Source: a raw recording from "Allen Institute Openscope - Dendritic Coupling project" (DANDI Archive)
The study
Two depths of a visual cortical area are imaged at once in awake head-fixed mice, free to run on a wheel, while they watch familiar visual patterns that are sometimes violated. The collection was made to ask whether coupling between apical dendrites and cell bodies depends on how well visual input matches predictions.

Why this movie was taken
It is one excerpt of many, not chosen for what it shows, and may be uneventful. Male mouse 631188 (Rbp4-Cre;Camk2a-tTA;Ai93, 152 days), anteromedial visual area; layer 5 pyramidal neurons express GCaMP6f (brighter when calcium rises with activity). Left: nominal depth 20 µm, aimed at apical dendrites. Right: 300 µm, aimed at cell bodies. Bright cells can ghost between panels. The clip lasts 50.12 s (160 frames, each averaging 3 raw frames taken at 9.5 Hz, about 0.31 s). Gabor sequences ('fixed' block: four 0.3 s images, then 0.3 s blank, every 1.5 s) run throughout; pattern-violating ones at 7.9–10.6, 30.4–33.1 and 45.4–49.6 s. Recorded running speed is 0 cm/s throughout. Motion-corrected and denoised by the authors; fixed contrast set separately per panel, gamma 0.7; scale not recorded.

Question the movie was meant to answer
Does activity in the dendritic and somatic planes change over time, is it related between planes, and does it differ between regular and pattern-violating sequences?

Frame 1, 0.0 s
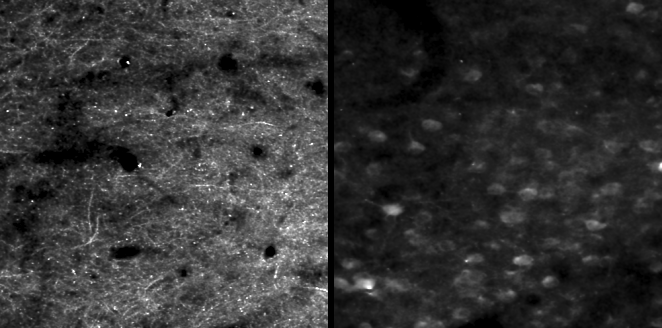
Layer 5 pyramidal neurons span the cortical depth: each soma sends an apical dendrite toward the surface, where it branches into a tuft in layer 1. From other work, the tuft receives much long-range and feedback input while basal dendrites receive more local and feedforward drive. Back-propagating spikes and dendritic calcium spikes can link the two compartments, but the tuft can also be active locally. The experiment asks whether that link changes when a familiar Gabor sequence is violated. GCaMP6f reports calcium entry, rising fast but decaying over hundreds of milliseconds, so it smooths over individual spikes.

At the start the mouse is still and regular sequences are running. The superficial plane holds a dense mesh of fine processes and bright puncta, with a few longer dendrite-like segments standing out; the sharp dark gaps are probably blood vessels, which lack indicator. In the deeper plane most somata are dim, some with darker centres because GCaMP is largely excluded from the nucleus. A few are much brighter, including one with a thin process leaving its soma. They may be active or may simply express more indicator; one frame cannot tell, nor can it show which tuft branches belong to which soma.

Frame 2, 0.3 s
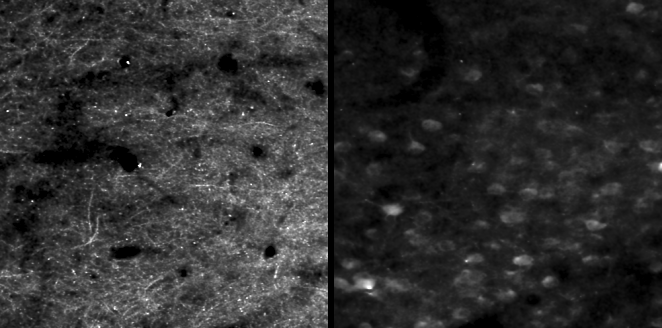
Calcium appears to fall in a few layer 5 compartments against a broader dimming of both planes. The mesh of fine processes and the deep tissue between somata each lose roughly a tenth of their displayed brightness in one frame. Because the drop is shared and uneven across each plane, it probably reflects many unresolved fibres quietening together, although a shift in focus or collected light could contribute.

In the deeper plane, one soma near the middle of the field that was among the brighter cells dims far more than this. It was therefore probably finishing a calcium transient that began before the clip, with GCaMP6f signal fading as calcium is pumped out and buffered. The soma with the visible process barely changes.

In the superficial plane, a short dendrite-like segment near the lower edge, on the side nearest the deeper panel, has nearly faded into the mesh. Neighbouring segments stay sharp, which argues against a general loss of focus. The drops in the two planes coincide, but one interval cannot show that they belong to the same neuron. Regular sequences are still running, so no violation is involved.

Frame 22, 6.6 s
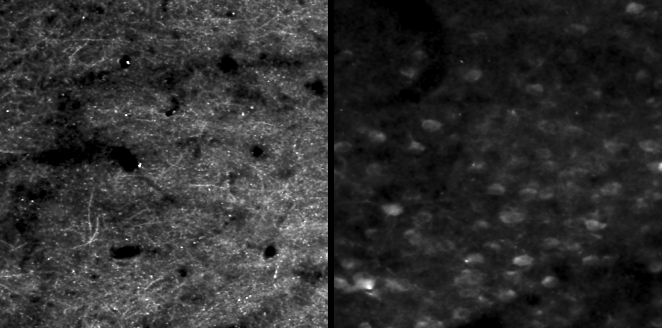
Sparse, cell-specific calcium changes continue through several familiar sequences. The clearest come from three somata in turn: a cell at the far edge of the deeper plane at 2.8 s, a soma in its upper middle at 4.1 s, and a cell at the panel boundary at 6.0 s. Each rises within a frame or two and decays over about a second, as short spike bursts would, and none has a clear tuft partner. Two of these are among the brightest cells at the edges, so their brightness is not high expression alone.

The soma with the visible process loses brightness over several seconds, and its process, distinct early on, is almost lost in the background by 6.6 s. A decline this slow outlasts the decay of a single GCaMP6f transient, so its firing probably tapered off, although a slow focus change could contribute.

In the superficial plane, a small cluster of puncta is brighter around 1.3 s and fades by 2.5 s, possibly a brief local event in tuft branches or axons; the straight segment just below it persists. The mesh brightens briefly as a whole at 5.0 s, together with the deeper plane. No response locked to each regular image is evident, though frame averaging could hide small ones.

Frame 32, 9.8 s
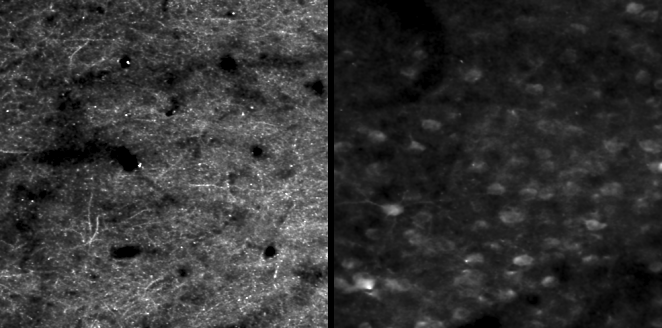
As the first pattern-violating sequence begins at 7.9 s, the layer 5 network shows only small responses. At 8.2 s one lower soma in the deeper plane and a compact spot in its upper middle brighten for about two frames. They rise just after the violation starts, but two small compartments are weak evidence that it drove them. Most somata and tuft segments do not change.

The fine processes of the previously dimming soma become visible again. They show faintly at 7.3 s, before the violation, and by 9.8 s run clearly to either side, probably as basal or oblique dendrites. The soma has risen slightly from its low point at 8.5 s, and in the tuft plane the curved branch beside the straight segment is brighter by about a third, more than the mesh around it. A new calcium rise in both compartments is therefore likely to be starting.

The whole field also brightens briefly at 7.9 and 9.8 s, and the fine texture of both planes begins a slow, shared change, so a slight axial tissue movement probably adds to what is seen. No strong violation effect is evident, although small responses could be missed.

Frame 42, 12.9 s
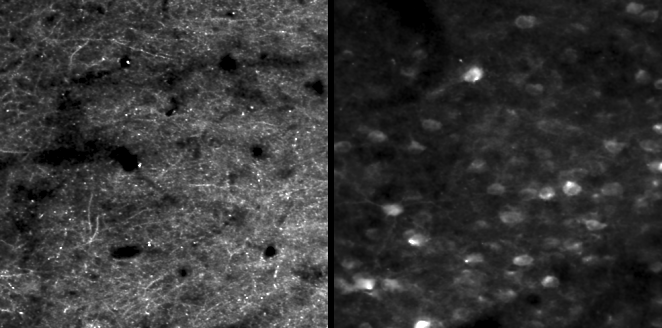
The clearest sign so far of linked activity between planes comes at 10.1 s, near the end of the violating sequences. The layer 5 soma with the visible processes flares together with its dendrites, so this is calcium entry, probably from a spike burst. In the same frame several widely scattered tuft pieces brighten sharply, including the curved branch beside the straight segment, which itself stays at baseline. They stay bright at 10.4 s and have largely faded by 10.7 s, while the soma declines more slowly. Thin dendrites usually clear calcium faster, and these segments are too unlike a soma to be its ghost. They may be one neuron's tuft, lit by back-propagating or dendritic calcium spikes. Both compartments rise within the same frame, so order is unresolved and the pairing rests on one event.

A second soma flares briefly at 10.7 s, and another toward the far side at 12.0 s, after regular sequences have resumed, with no clear tuft partner. At 12.9 s about five separated somata light up together, one with a process, while the tuft plane gains mainly puncta and one faint segment. Somatic activity therefore need not bring strong visible tuft activation, and this larger event is not violation-specific.

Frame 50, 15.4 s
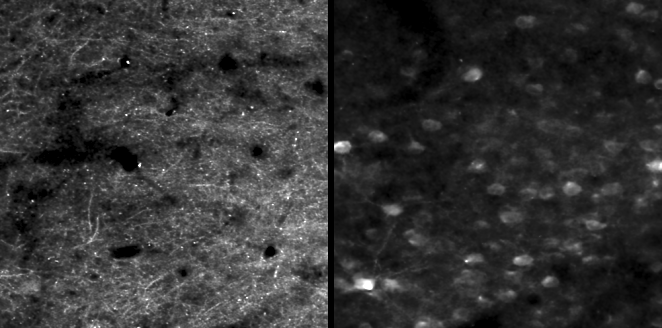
The burst of layer 5 activity peaks and decays, then other neurons take over, all during regular sequences. At 13.2 s the soma right of centre in the deeper plane reaches its peak and the dendrite of the upper active cell stays visible, while a soma just beside the bright lower-edge cell flares and the long tuft segment that was faint at 12.9 s brightens sharply. By 13.9 s that segment has faded, but the somata dim more gradually, consistent with slower calcium clearance in the larger compartment. The tuft did therefore join this event, though no branch can be assigned to a soma. A slight axial shift is also in progress, so part of the broad brightening of the deeper plane may be cells coming into focus.

A central soma then brightens modestly until about 15.1 s. At 15.4 s a soma near the panel boundary flares abruptly, and the bright cell at the lower edge brightens with its dendrites, probably through burst firing, so high expression alone cannot explain that cell. A soft, soma-sized glow at its matching superficial position is probably its ghost; no clear tuft activation accompanies these later flares.

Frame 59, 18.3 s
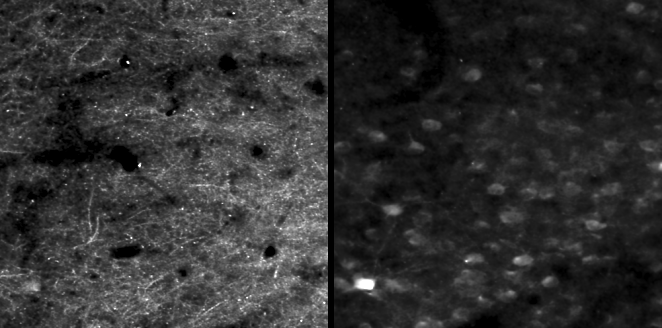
Layer 5 neurons keep firing in turn during regular sequences, and the tuft plane shows its own brief event. In the bright lower-edge cell, the dendrites peak at 15.8 s and have largely faded by 17.0 s, while the soma sits at the display limit until about then and is dimming by 18.3 s. Its thin dendrites probably clear calcium faster than the soma, with its larger volume. The soft superficial patch at the matching position peaks at about 16.4 s and has lost half its rise by about 18.0 s. As a ghost it is not clipped, so it suggests that the soma's calcium was already falling while the soma itself still looked saturated.

Two cells toward the far edge flare at 16.1 s. The soma near the panel boundary has largely decayed by 16.4 s as a central soma flares, followed at 17.0 s by a cell below the one with fine processes.

At 17.7 s a long tuft segment and several shorter pieces light up together, and they have mostly gone by 18.3 s. In the deep plane only a faint, soma-sized glow near the panel boundary rises and falls with them. It could be an out-of-focus partner; otherwise this was local tuft activity or a neuron whose soma is out of view. None of these needs a violation.

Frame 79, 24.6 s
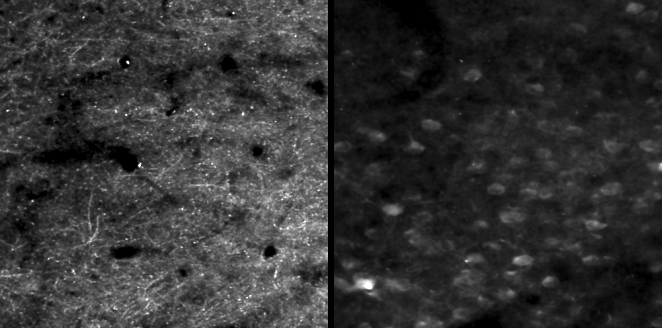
The layer 5 population settles into a quieter stretch during regular sequences, with two clear somatic events. A soma toward the far side of the deeper plane, away from the panel boundary, flares at 20.5 s, most strongly at one end. It has lost most of that signal by 21.4 s, as expected when a brief spike burst ends and calcium is cleared. In the same frame the long tuft segment that lit at 17.7 s lights again, more weakly, along with two of the pieces that joined it then. These branches therefore probably share a parent neuron. The far-side soma did not fire at 17.7 s, so it is a poor candidate for that parent despite the match at 20.5 s. The cell below the one with fine processes flares at 22.1 s without a clear tuft partner.

The bright lower-edge soma fades gradually, with a small rebound at about 23.3 s, and by 24.6 s its outline is no longer a uniformly clipped block. The slow tail and rebound suggest that its firing tapered rather than stopped. The soft superficial patch at its matching position disappears as it dims, which strengthens the ghost reading. The forked tuft segment and most of the mesh persist.

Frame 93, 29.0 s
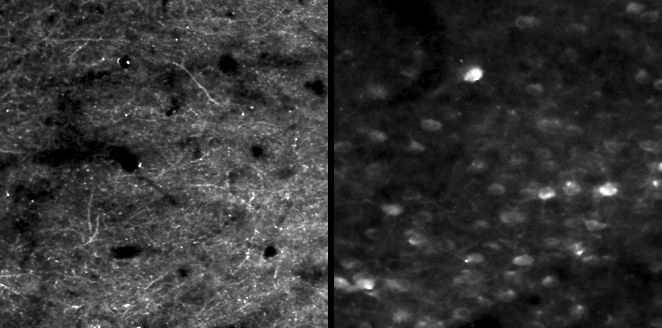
The layer 5 network moves from quiet to its broadest joint event of this stretch, all during regular sequences and before the next violation at 30.4 s. At 25.5 s a lower soma in the deeper plane flares for about a second as the fine mesh of the tuft plane brightens as a whole, probably from many unresolved fibres. At 26.8 s an upper soma begins to brighten, and by 27.4 s it flares and its fine processes show, as a spike burst would make them. A lower soma toward the far side flares more briefly in the same frame. A few sharp tuft spots and a short piece near the panel boundary brighten with them and have faded by 28.4 s, while the upper soma has only partly decayed. They are too small and off-position to be ghosts, but with two somata active they cannot yet be assigned. The cell at the panel boundary at the lower edge follows at 28.1 s and a soma in the upper middle at 28.4 s.

At 29.0 s the upper soma brightens again, suggesting renewed firing, as a row of three somata and several others flare. In the same frame a long tuft segment and several branched pieces light up. Shared input or a change in brain state could recruit both compartments together. This strengthens the link in timing between planes, but shows neither its direction nor any need for a violation.

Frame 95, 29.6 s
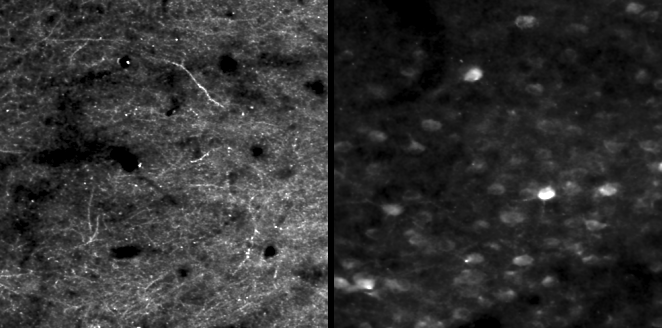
The joint event at 29.0 s breaks up into separate time courses, so the layer 5 neurons probably shared a trigger but fired for different lengths of time. In the row of three somata, the one nearest the panel boundary keeps brightening through 29.6 s, and two of its fine processes are clearest at 29.3 s, as expected from continued burst firing with calcium entering its dendrites. The other two somata, the upper soma and the smaller flares near the far edge are already fading as calcium is cleared, while a soma near the top joins at 29.3 s.

The tuft plane splits similarly. The long segment rises sharply to 29.3 s and stays bright at 29.6 s, along with a short segment and a beaded branch, while other branches fade. The long segment and the persistent soma rise together, making them a possible tuft-soma pair, but shared input to different neurons would look the same. The next violation has not started.

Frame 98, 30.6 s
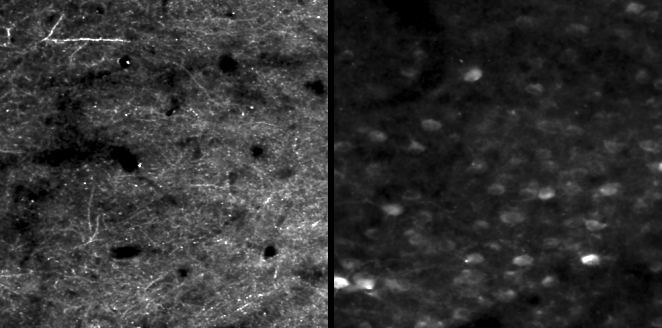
The layer 5 network passes activity to a different set of compartments as the first neurons clear their calcium. The long tuft segment has mostly faded by 29.9 s, while the persistent soma of the row dims more gradually through 30.6 s and loses its visible processes. That is the order expected if thin dendrites clear calcium faster, so they remain a possible pair.

At 30.3 s the lower soma toward the far side, which flared briefly at 27.4 s, flares again more strongly. In the same frame a forked tuft branch at the opposite upper edge lights along its length, as do several short pieces lower down. One of these, near the panel boundary, also lit with this soma at 27.4 s, so the two are a better-supported pair than the fork, which did not respond then. The fork may belong to another neuron, or be a distal branch that only the larger event reached. Soma and fork stay bright at 30.6 s while some short pieces weaken, and the soma at the panel boundary brightens to the display limit.

This switch falls at the edge of the violating block (30.4 s). Frame averaging may straddle its start, but an onset this early gives little support for a violation response.

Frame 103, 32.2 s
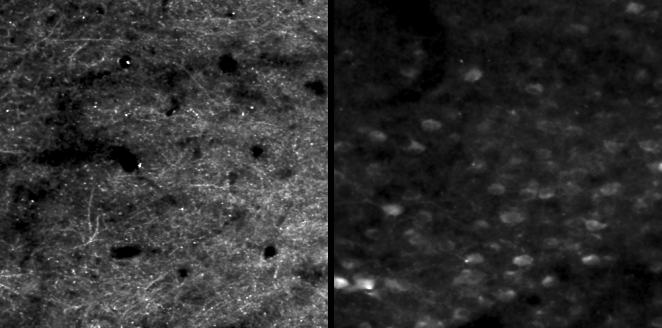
Most of the layer 5 network quietens during the violating sequences as calcium left from the preceding burst is cleared, but one cell stays strongly active. The soma at the panel boundary holds near the display limit from 30.6 to 31.8 s and only begins to fall by 32.2 s. That is too long for a single brief transient, so it probably kept firing through this part of the violation; it had already been active in bursts since 28.1 s, before the violation began.

The forked tuft branch loses most of its signal by 30.9 s, and the short active pieces on the side nearer the deeper panel fade with it. The lower soma that flared with them dims more slowly, with a small pause in its fall at 31.5–31.8 s, and remains faintly visible at 32.2 s. The upper soma and the persistent soma of the row also decline gradually. This repeats the dendrite-first decay seen earlier, which fits faster clearance in thin processes. The fork's faint trace persists, so it has returned toward baseline rather than left focus.

Both planes brighten diffusely for about a second around 31.5 s, as they also did during regular sequences. No new soma or branch flares strongly from 30.9 to 32.2 s, so these violations have so far evoked no obvious coordinated response, although weak or sparse responses could be missed.

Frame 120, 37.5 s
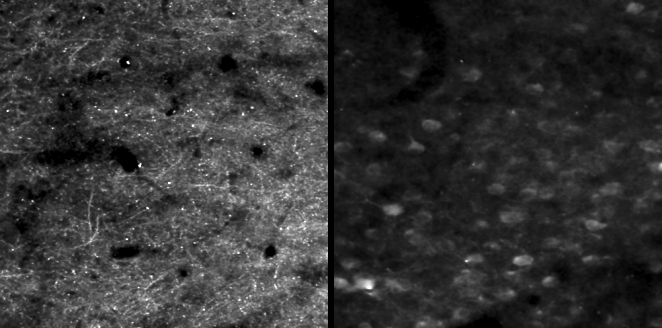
Layer 5 compartments fire sparsely around the end of the violating sequences and on into the regular ones. At 33.1 s a short tuft segment and nearby puncta light up. No deep soma clearly flares with them, and the segment is back in the mesh by 34.0 s. In V1 layer 5 neurons, almost every tuft event is also seen at the soma [PMC6974354], so this is more likely the tuft of a neuron whose soma is outside the imaged plane than a purely local event. It falls at the violation's end, but a single event is weak evidence for a mismatch response.

At 34.0 s, after regular sequences resume, two other tuft pieces near the far lower edge flare strongly as an upper soma in the deeper plane brightens. All have faded by 34.7 s, so their timing matches but their identity is unknown.

The soma at the panel boundary, dimmed by 33.1 s, flares again at 35.6 s, probably with renewed spiking and without clear tuft activation. By 37.5 s the earlier active somata have dimmed further, while both planes brighten diffusely, probably from many unresolved fibres. The forked branch persists at baseline.

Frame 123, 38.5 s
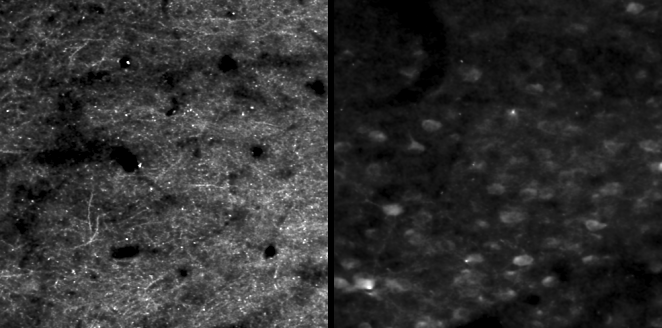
The layer 5 network stays quiet during regular sequences, apart from one small, abrupt calcium event in the deeper plane. A compact spot in the upper middle of that plane, faint through 38.1 s, brightens sharply at 38.5 s with hints of short processes around it. It is much smaller than neighbouring somata, so it is probably an apical dendrite crossing the plane nearly end-on, or the tip of a soma lying mostly out of focus. If it is an apical trunk, its soma lies deeper than this plane. A spike burst or a dendritic calcium event could produce so quick a rise. Nearby somata hold steady, which argues against a focus shift.

The tuft plane shows no clear new active branch: the forked branch and other long segments keep their baseline signal, and the puncta only flicker. This event therefore has no visible tuft partner, though the neuron's tuft may lie outside the imaged plane.

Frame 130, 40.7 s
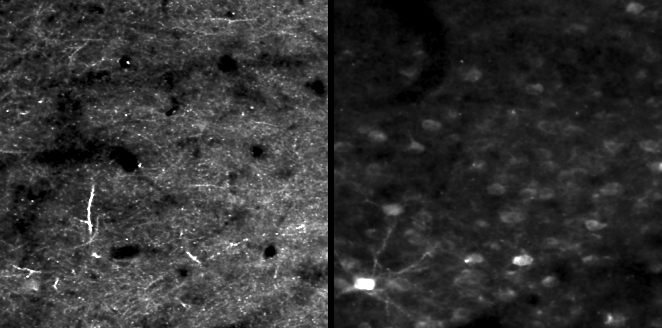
Layer 5 neurons move from quiet to another joint event, again during regular sequences and well before the next violation at 45.4 s. The compact deep spot fades by 39.1 s, so it was a brief calcium transient, and little follows until 40.3 s. Then a lower-middle soma flares and its neighbour begins to rise, as a straight tuft segment and several short pieces light up. The bright lower-edge cell has only begun to rise. By 40.7 s it reaches the display limit and its dendrites stand out, as a spike burst would make them, while more tuft pieces join. One dendrite runs up to a neighbouring soma that stays steady, so it probably belongs to the lower-edge cell.

The first tuft pieces match the lower-middle soma's onset better, but faster calcium rise in thin dendrites leaves pairing open. The curved branch beside the straight segment stays at baseline, the reverse of 10.1 s, when the curved branch lit and the straight one did not. In V1 layer 5 neurons sibling tuft branches are almost always active together, with about 3% of events confined to one branch [PMC6974354], so these two probably belong to different neurons. The lower-edge cell's flare at 15.4 s lacked clear tuft activity, so planes do not always activate together.

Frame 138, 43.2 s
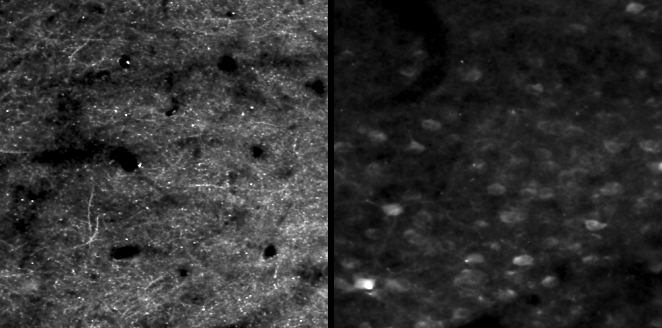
Calcium clears from the joint event in stages, leaving the layer 5 network quiet before the next violation. In the tuft plane most short pieces have already weakened by 41.0 s, but the straight segment stays bright and a thin segment near the top edge only then reaches its peak; by 41.6 s both are near baseline. Active tuft branches therefore differed in when calcium peaked and how long it stayed high, perhaps because they belong to different neurons.

The lower-edge cell's dendrites largely fade by 41.6 s. Its soma falls more slowly but has lost about three quarters of its rise by 43.2 s; it still looks bright because its resting signal is high. The unclipped ghost in the superficial plane loses half its rise within about 0.8 s of its peak. This decay is much quicker than after the 15.8 s flare and needs little continued firing. The dendrite reaching the steady neighbour fades with that cell's other dendrites, supporting the earlier assignment. The lower-middle soma also declines.

The straight segment is again about as faint as the curved branch beside it, which held steady through the event. Its earlier brightness was thus activity, not expression.

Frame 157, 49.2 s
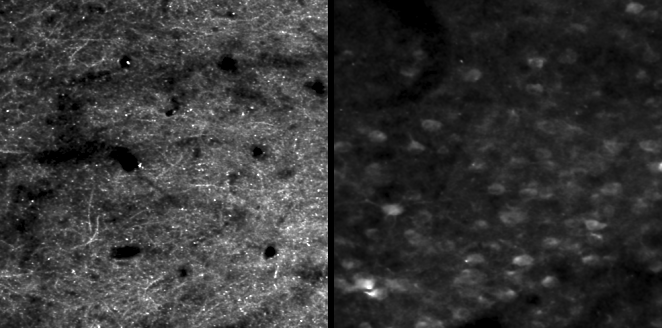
Layer 5 compartments again fire one at a time across the start of the violating block, and a few cells become active near its end. At 44.1 s, during regular sequences, an upper soma in the deeper plane flares and is near baseline by 45.1 s, fitting a short spike burst without a clear tuft partner. At 46.0 s, just after violations begin, an oblique tuft segment near the lower edge, toward the deeper panel, lights along its length and is gone by 47.3 s. The lower soma that flared at 27.4 and 30.3 s rises from 46.3 s and peaks at 46.6 s, and the short tuft piece near the panel boundary that lit with it both times lights again. Three matching events make that piece and soma the best-supported pair so far. The oblique segment did not join the earlier two and starts slightly before the soma, so it may belong to another neuron. The fork stays dark.

At 49.2 s another upper soma brightens with a few weaker ones, while both planes brighten diffusely and the tuft plane gains scattered puncta. Similar events occurred during regular sequences, so a violation response remains unproven.

A small cell or process beside the lower-edge cell flares at 44.1, 46.3 and 48.9 s, each time rising within a frame or two and then decaying. These are calcium transients, and because the lower-edge soma does not follow them it is probably a separate neighbouring cell.

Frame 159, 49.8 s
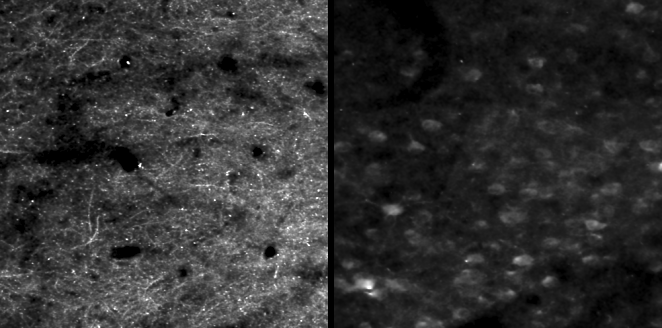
Layer 5 activity passes from somata to a few tuft branches just as the last violating sequence ends (49.6 s). In the deeper plane, the upper soma that brightened at 49.2 s peaks at 49.5 s and has dimmed by 49.8 s, as calcium clears after a short spike burst. The diffuse brightening of both planes fades over the same frames. At 49.8 s a horizontal tuft segment in mid-field and a small branched piece near the edge facing the deeper panel light up sharply, with a few short pieces nearby. No soma clearly flares with them, so they probably belong to neurons with somata out of view, although local dendritic activity is possible.

The small cell beside the lower-edge soma weakens by 49.8 s while most neighbours hold steady, completing its third calcium transient since 44.1 s.

Across the clip so far, activity varies in both planes and sometimes coincides, but it also occurs in either alone. Joint events during regular sequences show that violations are not required; so few trials cannot exclude a weak violation effect.

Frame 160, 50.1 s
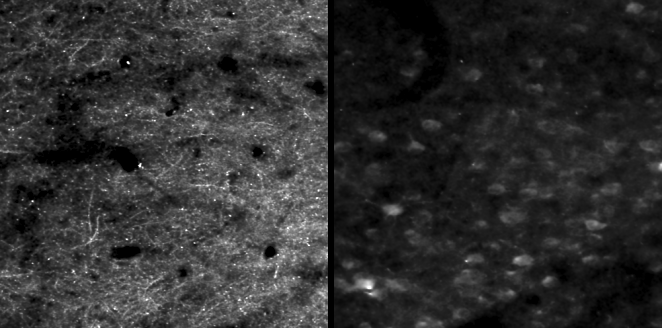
The tuft branches that lit at 49.8 s are already clearing their calcium, so this was a brief event rather than the start of sustained dendritic activity. By 50.1 s the mid-field horizontal segment has lost much of its brightness, and the small branched piece near the edge facing the deeper panel has dropped to a faint trace. Both remain traceable, and a second horizontal segment below them stays sharp, which argues against a focus shift. The mesh as a whole has dimmed since 49.2 s, but far less than these branches.

In the deeper plane, the upper soma that peaked at 49.5 s is now close to its surroundings, while no soma newly flares. The tuft event therefore still has no visible somatic partner. It came just after the last violating sequence, but a single event cannot show that the violation caused it.

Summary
Layer 5 pyramidal neurons combine input to their somata and basal dendrites with input to an apical tuft near the surface. GCaMP6f reports calcium entry in each compartment, mostly during spike bursts or dendritic spikes. In this still mouse, activity was sparse and moved between cells, with a few joint events. A soma, its dendrites and tuft segments brightened together at 10.1 s, and several somata with a long tuft segment at 12.9–13.2 s. The lower-edge cell flared with its basal dendrites at 15.4–15.8 s without clear tuft activity. At 29.0–29.6 s, a row of somata and several tuft branches were active, followed by a forked branch and another soma at 30.3 s. At 40.3–40.7 s, tuft pieces lit as several somata flared. Thin dendrites usually dimmed before somata, as faster calcium clearance would produce. Tuft events without a clear somatic partner came at 17.7, 33.1 and 49.8 s. Between these events single somata fired, and both planes brightened diffusely for about a second several times (5.0, 25.5, 31.5, 37.5 and 49.2 s), probably from many unresolved fibres.

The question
Activity changes over time in both planes: this is answered clearly. A relation between planes is answered partly. Tuft and soma signals rose together around 10.1, 13.2, 29.0–29.6, 30.3 and 40.3–40.7 s, but many somatic flares lacked clear tuft activity, as in other V1 layer 5 neurons, where about 40% of somatic events do not reach the distal tuft [PMC6974354]. One pairing recurs: a lower soma and a short tuft piece near the panel boundary lit together at 27.4, 30.3 and 46.3–46.6 s. That supports, but does not prove, one neuron, because no branch can be traced to a soma. A difference between sequence types is not answered. The 10.1 s event fell within a violating block and one boundary soma stayed bright through much of the second, but larger joint events occurred during regular sequences, and the diffuse brightenings came in both. In another recording from this mouse, somata also flared on a blank screen. Three short blocks cannot exclude a weak effect.

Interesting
1. Two adjacent tuft branches never fired together strongly: the curved one lit at 10.1 s while the straight one stayed at baseline, and at 40.7 s the reverse happened. Sibling branches in V1 layer 5 tufts are almost always active together [PMC6974354], so these probably belong to different neurons; branch-specific calcium spikes remain possible. The contrast is certain, the interpretation is not. Sparse labelling with a z-stack reconstruction, followed by imaging of both branches, would decide.

2. The lower-edge soma cleared at different rates after its two flares. Its unclipped ghost lost half its rise in about 1.6 s after the first, with a slow tail and a small somatic rebound at 23.3 s, but in about 0.8 s after the second. Longer, tapering firing after the first flare is likely; slower calcium handling or indicator saturation is possible. Confidence is moderate, because the soma itself is clipped and the ghost is an indirect measure. Unclipped traces with simultaneous cell-attached recording would test it.

3. Fine structure in both planes, even where little activity occurs, shifts together from about 9 s, is most different at 13–17 s and largely returns by about 33 s. I am fairly confident this is a slow, reversible axial shift, perhaps from posture or blood volume, which could mimic weak activity. It overlaps a period of many somatic flares, but their sharp rises and decays show that most of those were real transients. Matching frames to a z-stack and to body video would test it.

